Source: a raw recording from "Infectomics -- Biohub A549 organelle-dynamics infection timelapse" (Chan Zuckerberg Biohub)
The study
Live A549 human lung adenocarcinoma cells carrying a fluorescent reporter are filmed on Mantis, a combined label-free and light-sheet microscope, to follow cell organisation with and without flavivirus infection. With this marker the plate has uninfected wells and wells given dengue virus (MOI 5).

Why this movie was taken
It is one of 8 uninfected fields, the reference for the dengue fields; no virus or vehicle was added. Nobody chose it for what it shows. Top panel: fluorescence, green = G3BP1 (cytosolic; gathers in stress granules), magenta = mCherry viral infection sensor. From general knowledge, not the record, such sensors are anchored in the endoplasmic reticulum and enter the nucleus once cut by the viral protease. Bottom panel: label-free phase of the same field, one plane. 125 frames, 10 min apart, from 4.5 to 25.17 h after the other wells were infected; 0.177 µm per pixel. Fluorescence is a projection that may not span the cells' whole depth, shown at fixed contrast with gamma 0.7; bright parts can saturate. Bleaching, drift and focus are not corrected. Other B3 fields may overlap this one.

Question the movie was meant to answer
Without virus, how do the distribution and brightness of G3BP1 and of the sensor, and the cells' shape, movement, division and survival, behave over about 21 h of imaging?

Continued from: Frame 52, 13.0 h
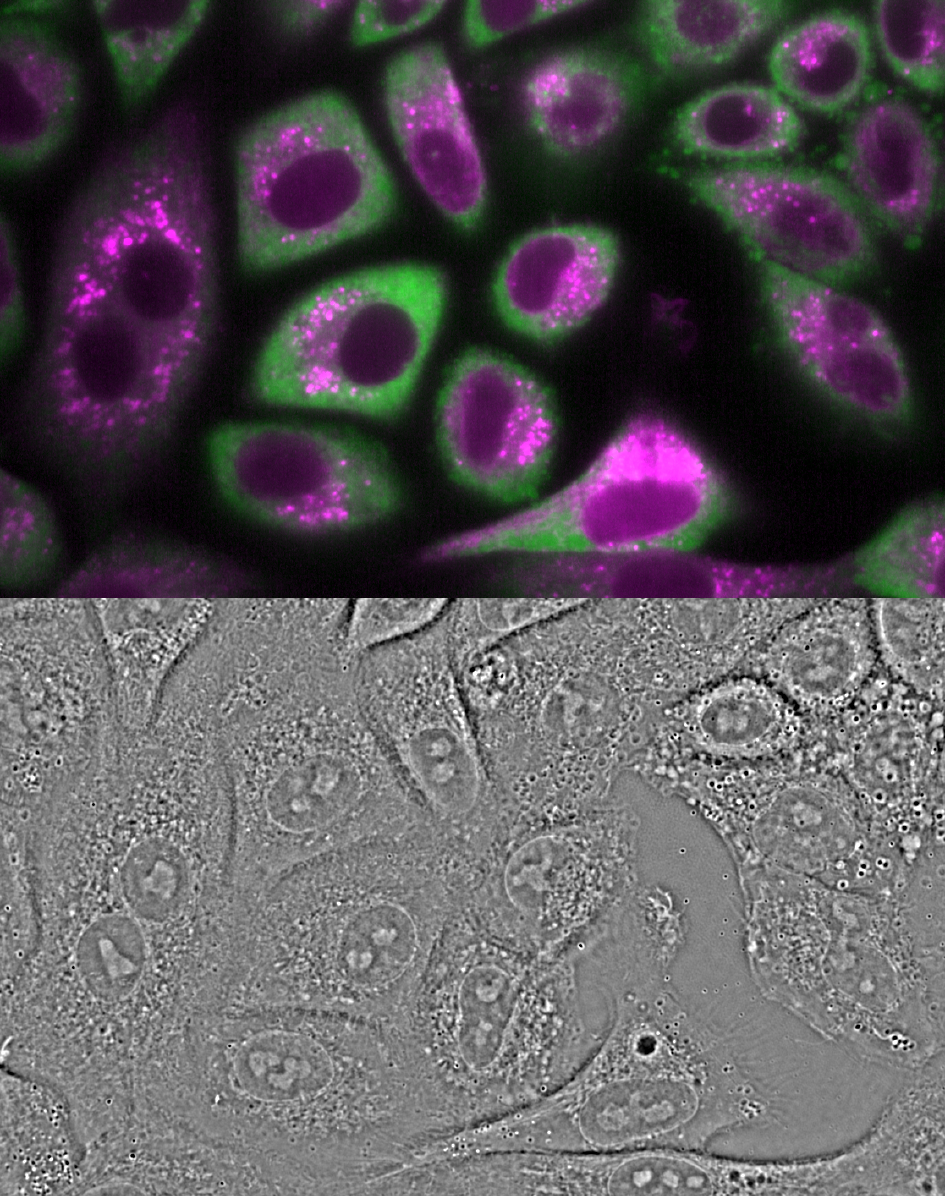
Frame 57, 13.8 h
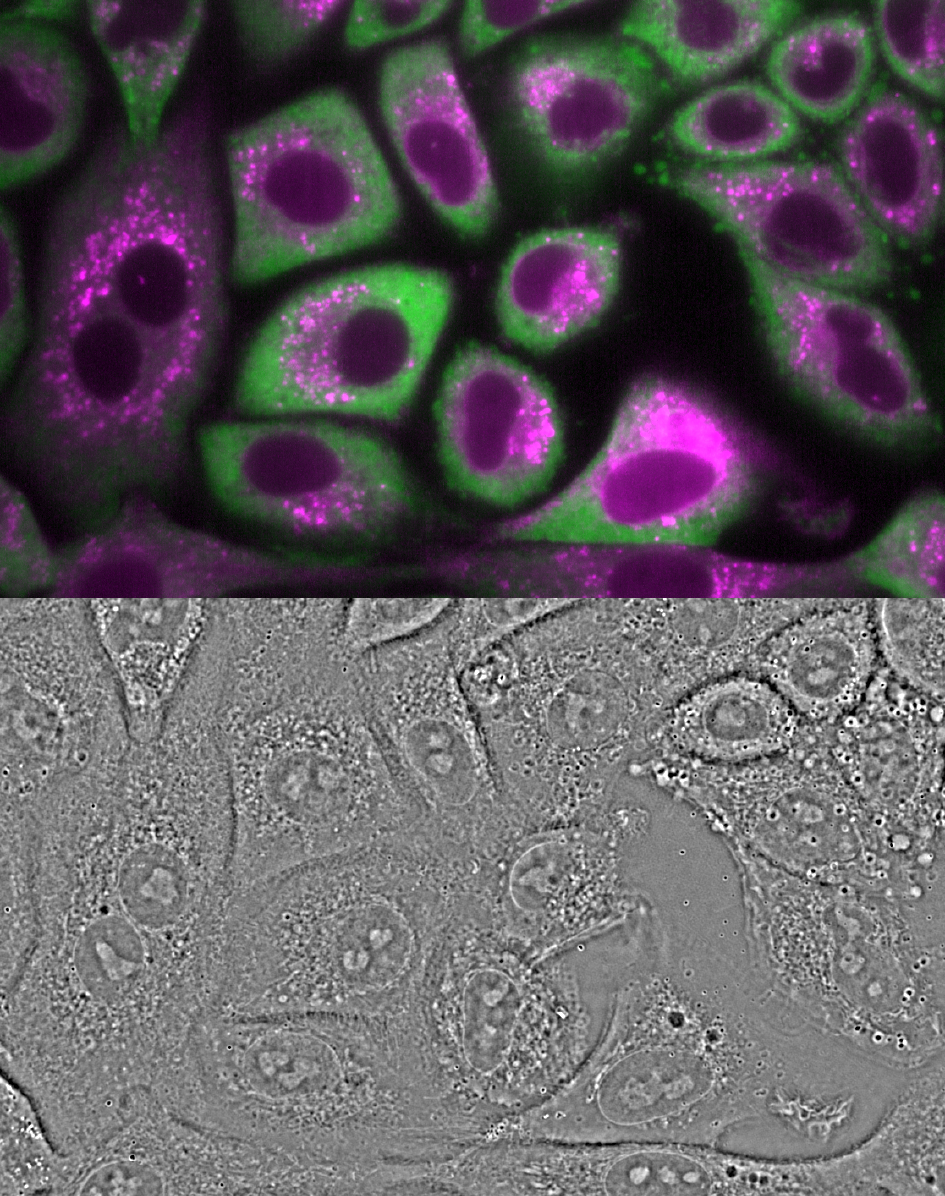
The spindle cell keeps turning: its active edge sweeps around its gap-facing side. A ruffle patch travels stepwise from the upper gap at 13.0 h to the nucleus's far side by 13.8 h, a shift of about 43 µm, or roughly 1 µm per minute along its path, while the nucleus moves only a few micrometres. Actin assembly probably shifts along a broad lamella. A faint sensor haze linking body and ruffles strengthens the view that they belong to this cell. Sensor-rich cytoplasm broadens toward the new front, and the tail shortens. The round body persists in phase but looks smaller, compatible with a shrinking macropinosome, though a focus change could do the same.

The compact daughter and the undivided cell below it keep remodelling their lamellae, and a long fold builds between them, probably where their sheets meet or overlap.

G3BP1 sharpens again in the upper and right-hand cells, supporting the earlier optical explanation. The binucleate cell's puncta shift around its nuclei without changing their overall spread. Cytoplasmic G3BP1 remains smooth, and no cell divides.

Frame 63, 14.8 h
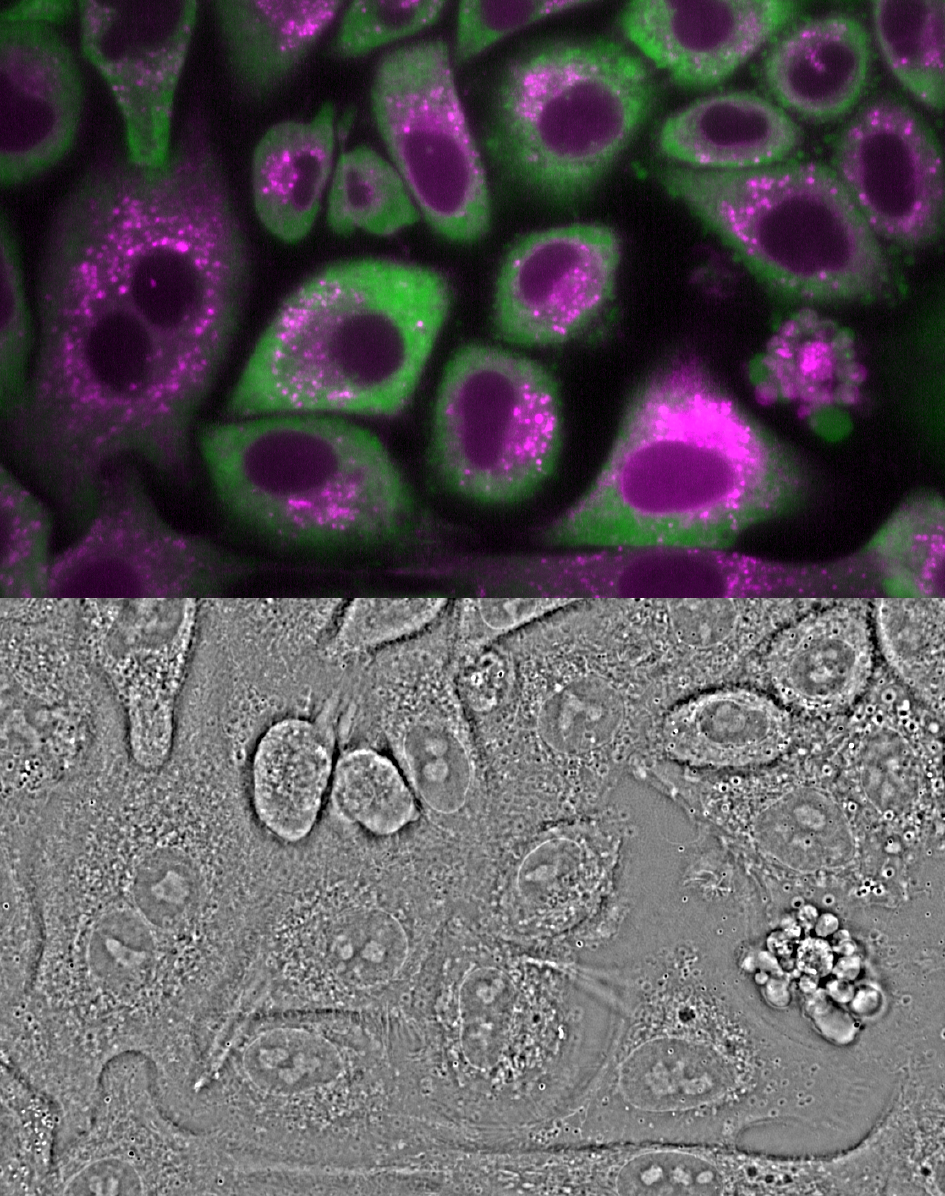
Uninfected cells both divide and die in this interval. The right-hand cell bordering the gap was still spread with a lobed nucleus at 14.5 h, but by 14.7 h it had collapsed into a cluster of blebs. Sensor is concentrated at its core and G3BP1 fills a few outer blebs. Such rapid blebbing suggests apoptosis, with actomyosin squeezing cytoplasm outward, though no caspase or membrane-integrity marker is present. No stress granules preceded the collapse. Its cause is unknown, but death here sets a background for the dengue wells.

The polygonal cell beside the binucleate cell lost its nuclear outline by 14.3 h and rounded by 14.5 h. It became two daughters by 14.8 h, with thin retraction fibres beside them. One daughter shows most of the visible sensor puncta, so vesicle inheritance may be unequal, although the projection could miss some.

The fold between the compact daughter and the undivided cell below it sharpened into a ridge by 14.2 h, then relaxed. Small ruffle patches reappear in the upper gap at about 14.2 h and, with sensor, at 14.7 h. If they belong to the spindle cell, new ruffles keep starting on that side.

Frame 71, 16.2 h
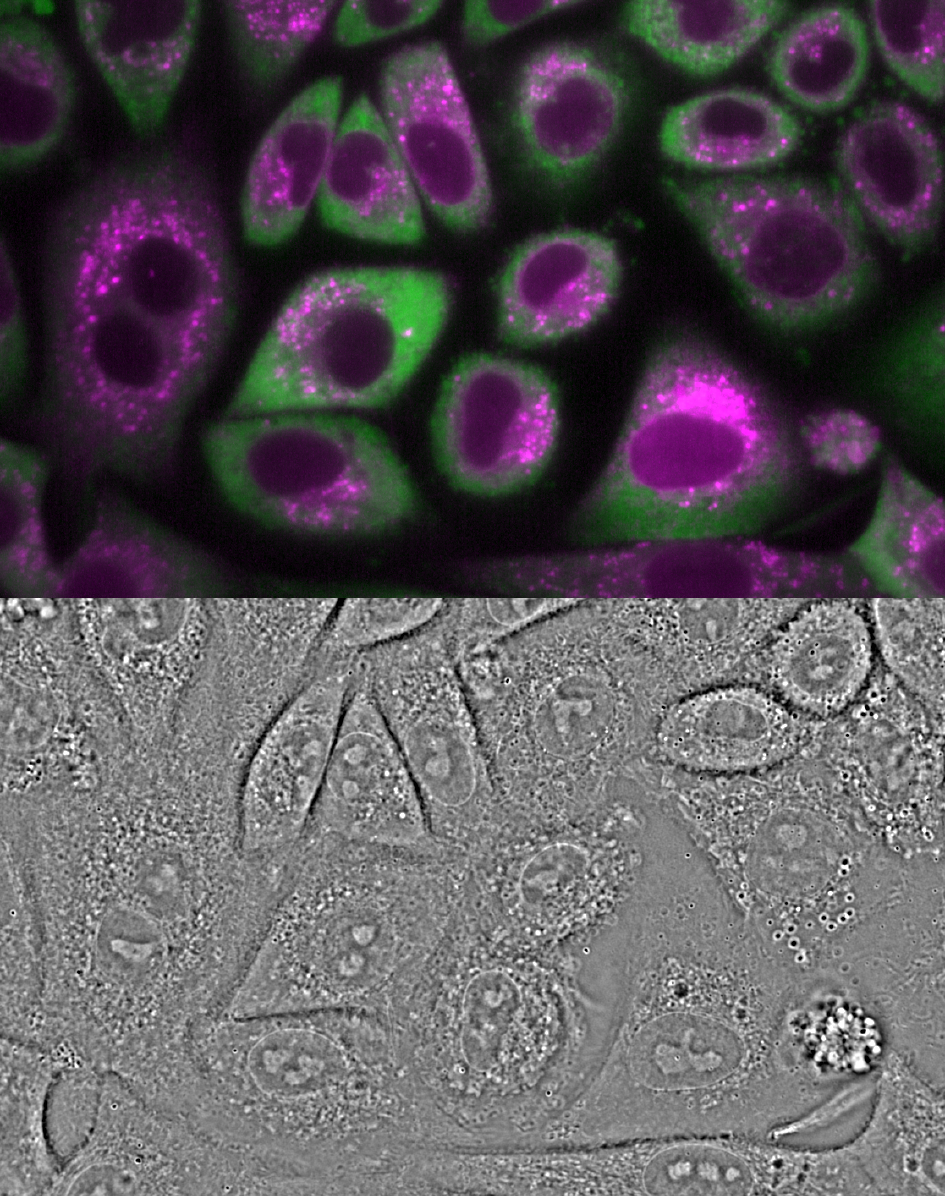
The dead cell is condensing. By about 15.3 h the remnant loses its large G3BP1-filled blebs and its bright sensor core breaks up, and it shrinks from roughly 19 to 14 µm across by 16.2 h. This fits late apoptosis, with blebs shed, reabsorbed or leaking cytosol; nothing here reports membrane integrity. The remnant shifts about 14 µm, perhaps pushed or carried by surrounding lamellae, and no neighbour visibly engulfs it.

The newest daughters respread within about half an hour. Both elongate by 15.3 h and nucleoli are clear by 16.2 h, much faster than the first pair, perhaps because they stay wedged against neighbours. Both now hold plentiful sensor puncta, so the unequal inheritance suggested at 14.8 h probably reflected incomplete projection or tight packing.

The spindle cell loses its upper-gap ruffles by 15.3 h and spreads toward the lower gap, while its nucleus barely moves. Long lamellar folds appear progressively farther toward that gap, possibly as one travelling ruffle. Living cells show no stress granules, even beside the dead one.

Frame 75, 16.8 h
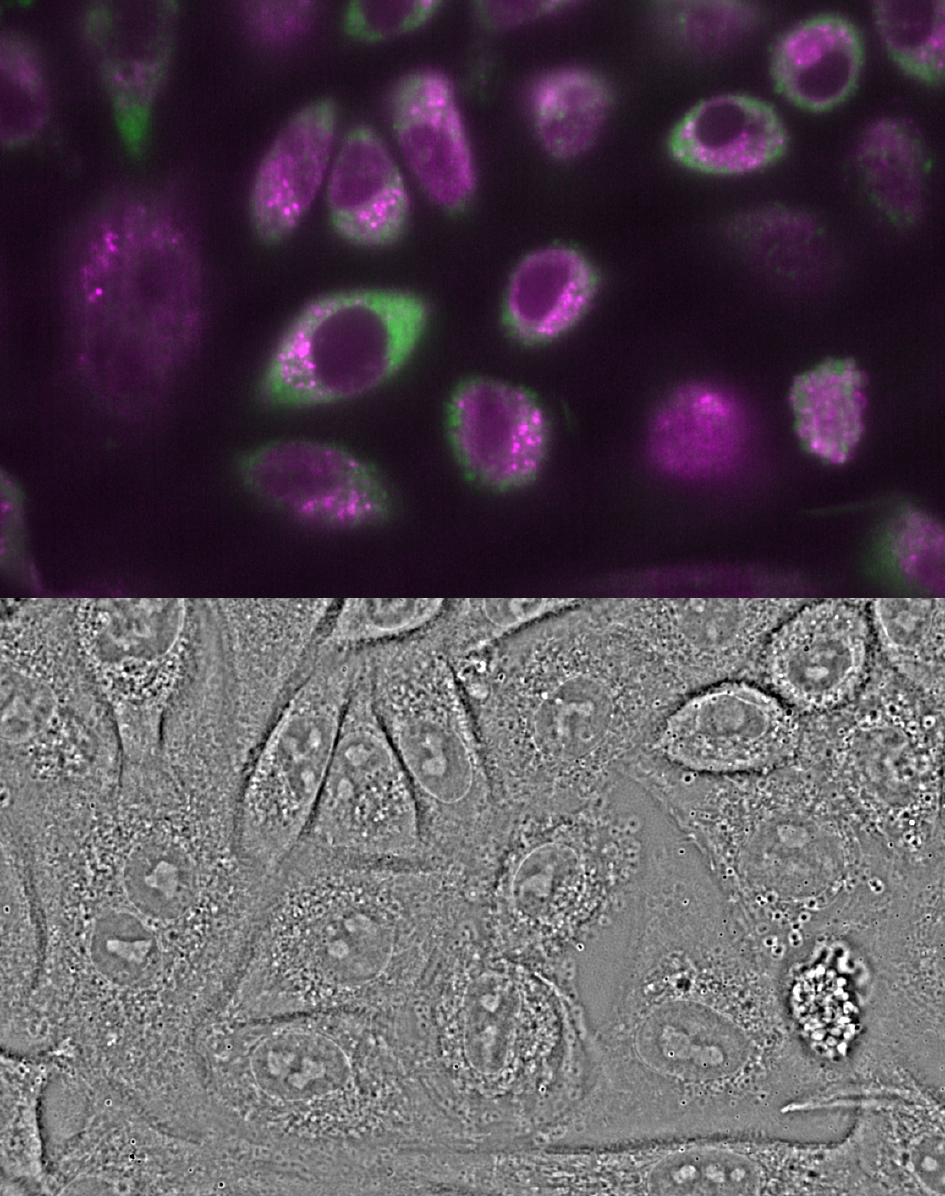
Living cells keep their shape and organisation over this interval, and the sharp G3BP1 and sensor loss at 16.8 h is not a biological collapse. Phase still shows intact nuclei and spread cytoplasm, so the fluorescence section has probably risen. That exposes cell height: the binucleate, spindle and right-hand cells nearly vanish, as expected for flat cells, while compact neighbours and daughters stay in section.

The dead remnant also remains bright, so it stands above the monolayer, and its brightness depends on its height as well as its contents. It turns from round to oval by 16.5 h and is upright by 16.7 h, suggesting a loose body being rolled or deformed.

Ruffling continues: a fold in the lower gap disappears by 16.3 h and another forms by 16.8 h, while curved ridges build beside the undivided cell below the compact daughter. Faint G3BP1 streaks there suggest folds rising off the substrate. The upper-left cell's lower end narrows into a thick, G3BP1-filled process. No stress granules or divisions are evident.

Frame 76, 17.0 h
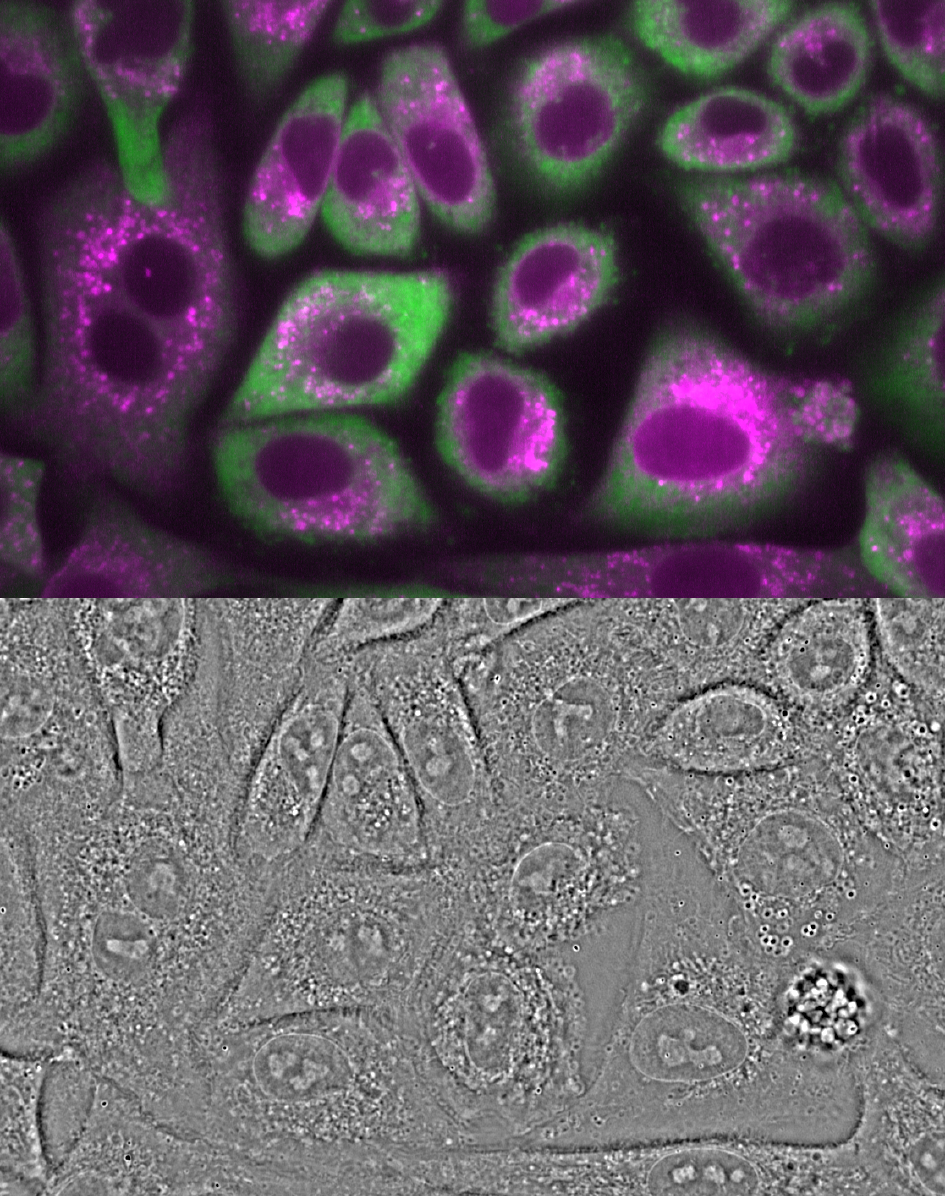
The living cells have kept their G3BP1 and sensor: both return within 10 minutes, too fast for resynthesis, while phase shows the same nuclei and spread bodies. This confirms the shifted-section explanation at 16.8 h. G3BP1 is again smooth and cytoplasmic with no stress granules, and nuclei keep diffuse sensor. The spindle cell's dense sensor puncta crowd the gap-facing side of its nucleus, and the binucleate cell's puncta surround both nuclei. Apparent brightness and nuclear signal therefore depend on section height, which matters when comparing dengue wells.

The dead remnant does the opposite, dimming slightly as its neighbours brighten, which supports its lying above them. It is round again, so it is probably rolling or settling.

The upper-left cell's G3BP1-filled process reaches the binucleate cell's edge; it shows in both sections, so it is probably thick, and its extra length is mostly optical. The fold in the lower gap has flattened, another short-lived ruffle. No cell divides.

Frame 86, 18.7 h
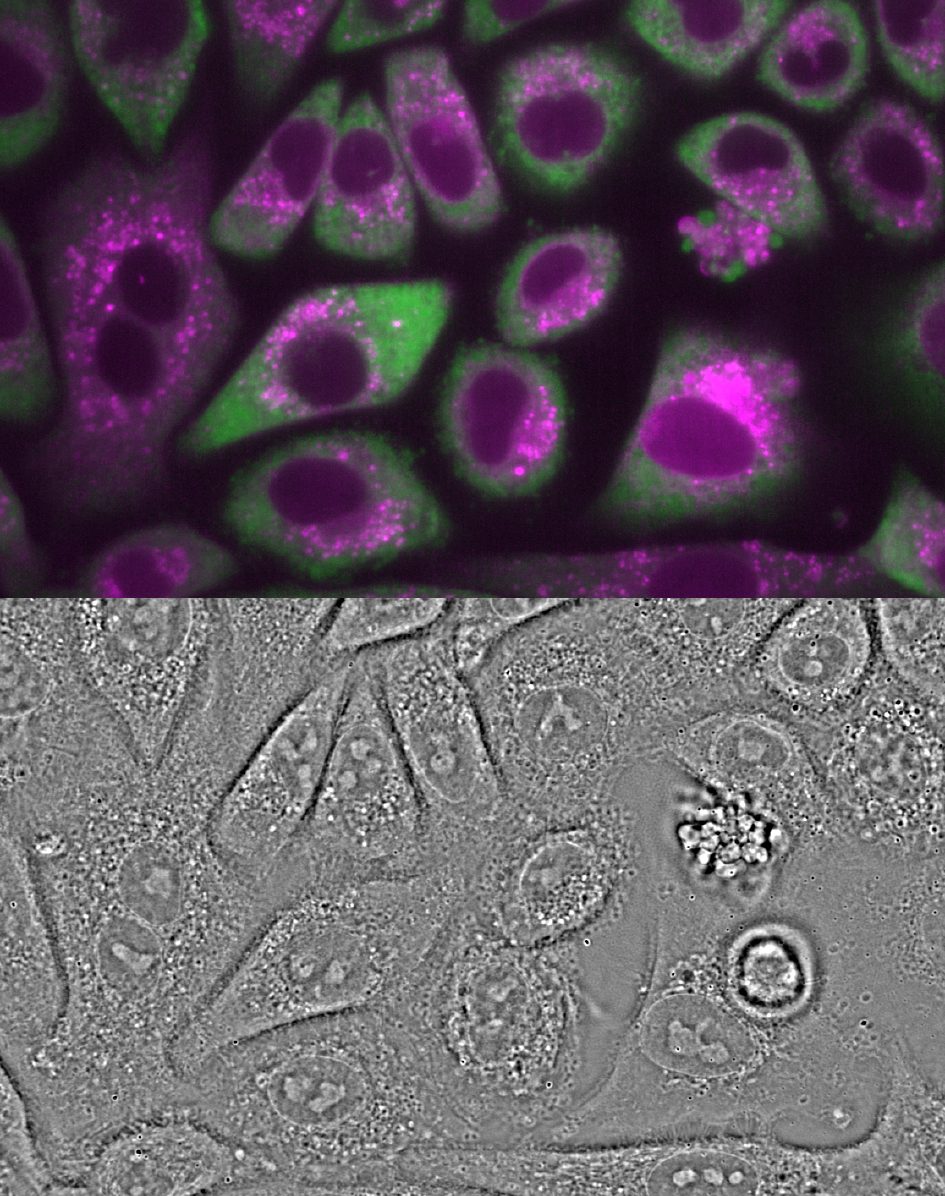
A second uninfected cell dies. The flat cell above the first remnant was still spread with an intact nucleus at 17.7 h; by 17.8 h it had collapsed into blebs, again suggesting apoptosis. G3BP1 fills some outer blebs, sensor puncta pack the core, and one rounded compartment holds diffuse sensor without G3BP1, possibly nuclear contents. No stress granules preceded the collapse. By 18.7 h the blebs have shrunk and drawn together, while the lens-shaped neighbour has spread into the vacated space.

The first remnant has shifted about 12 µm against the spindle cell's sensor-rich region. From 17.5 h its fine blebs give way to a few large lobes, and its phase outline is a smooth, haloed sphere by 18.7 h. Swelling as volume control fails could explain this, but its fluorescence stays mottled and weakens, so lifting out of focus may contribute; engulfment is not shown.

The upper-left cell withdraws its G3BP1-filled process and broadens, a real retraction. A lower-left cell mixes its sensor through the cytoplasm, rounds by 17.8 h, then reappears smaller, refills a nucleus with sensor by 18.5 h and respreads. This is probably mitosis, with the sister outside the field.

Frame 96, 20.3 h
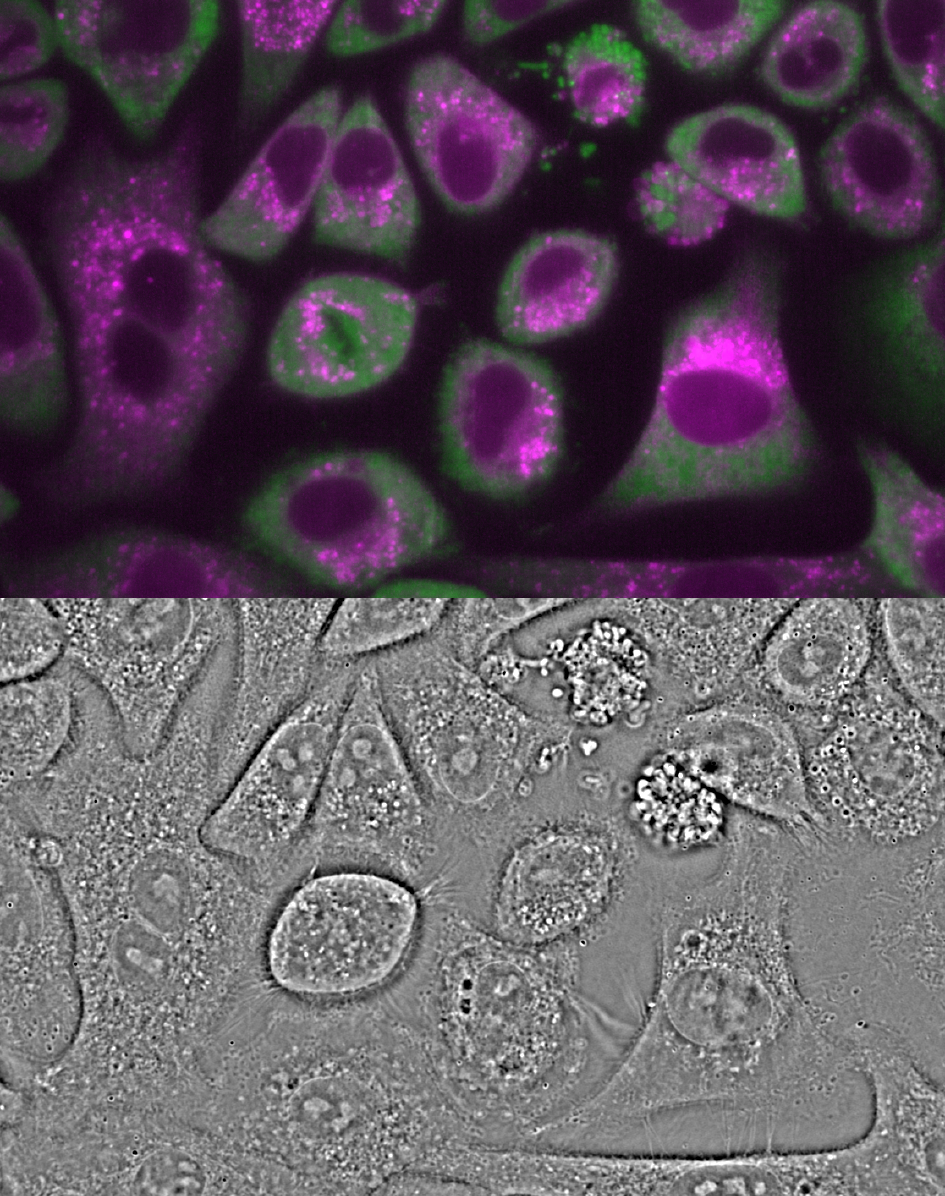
Death and division run side by side. A third cell, at the upper centre, collapses: it was spread with an intact nucleus at 18.7 h, grew G3BP1-filled beads at its edge by 19.2 h, and was a blebbing mass by 19.3 h, again suggesting apoptosis. G3BP1-containing fragments remain nearby, probably shed blebs or torn retraction fibres. The edge beads are more likely early blebs than stress granules. A neighbouring daughter has broadened into the vacated space.

The G3BP1-rich cell beside the binucleate cell enters mitosis. Its nucleus is intact at 20.0 h as its pointed ends draw in; by 20.3 h it is round, without a nuclear outline, and trails retraction fibres. Its G3BP1 dims, probably partly from mixing into nuclear volume. A cell at the upper-left edge, beside the one that withdrew its process, rounds by 19.8 h and is two cells by 20.3 h, another division.

The first remnant vanishes between 19.0 and 19.2 h, briefly leaving a granular patch at the spindle cell's edge. It may have floated off or burst, and engulfment is not excluded. The second shifts about 10 µm and rounds up, while the spindle cell extends toward it.

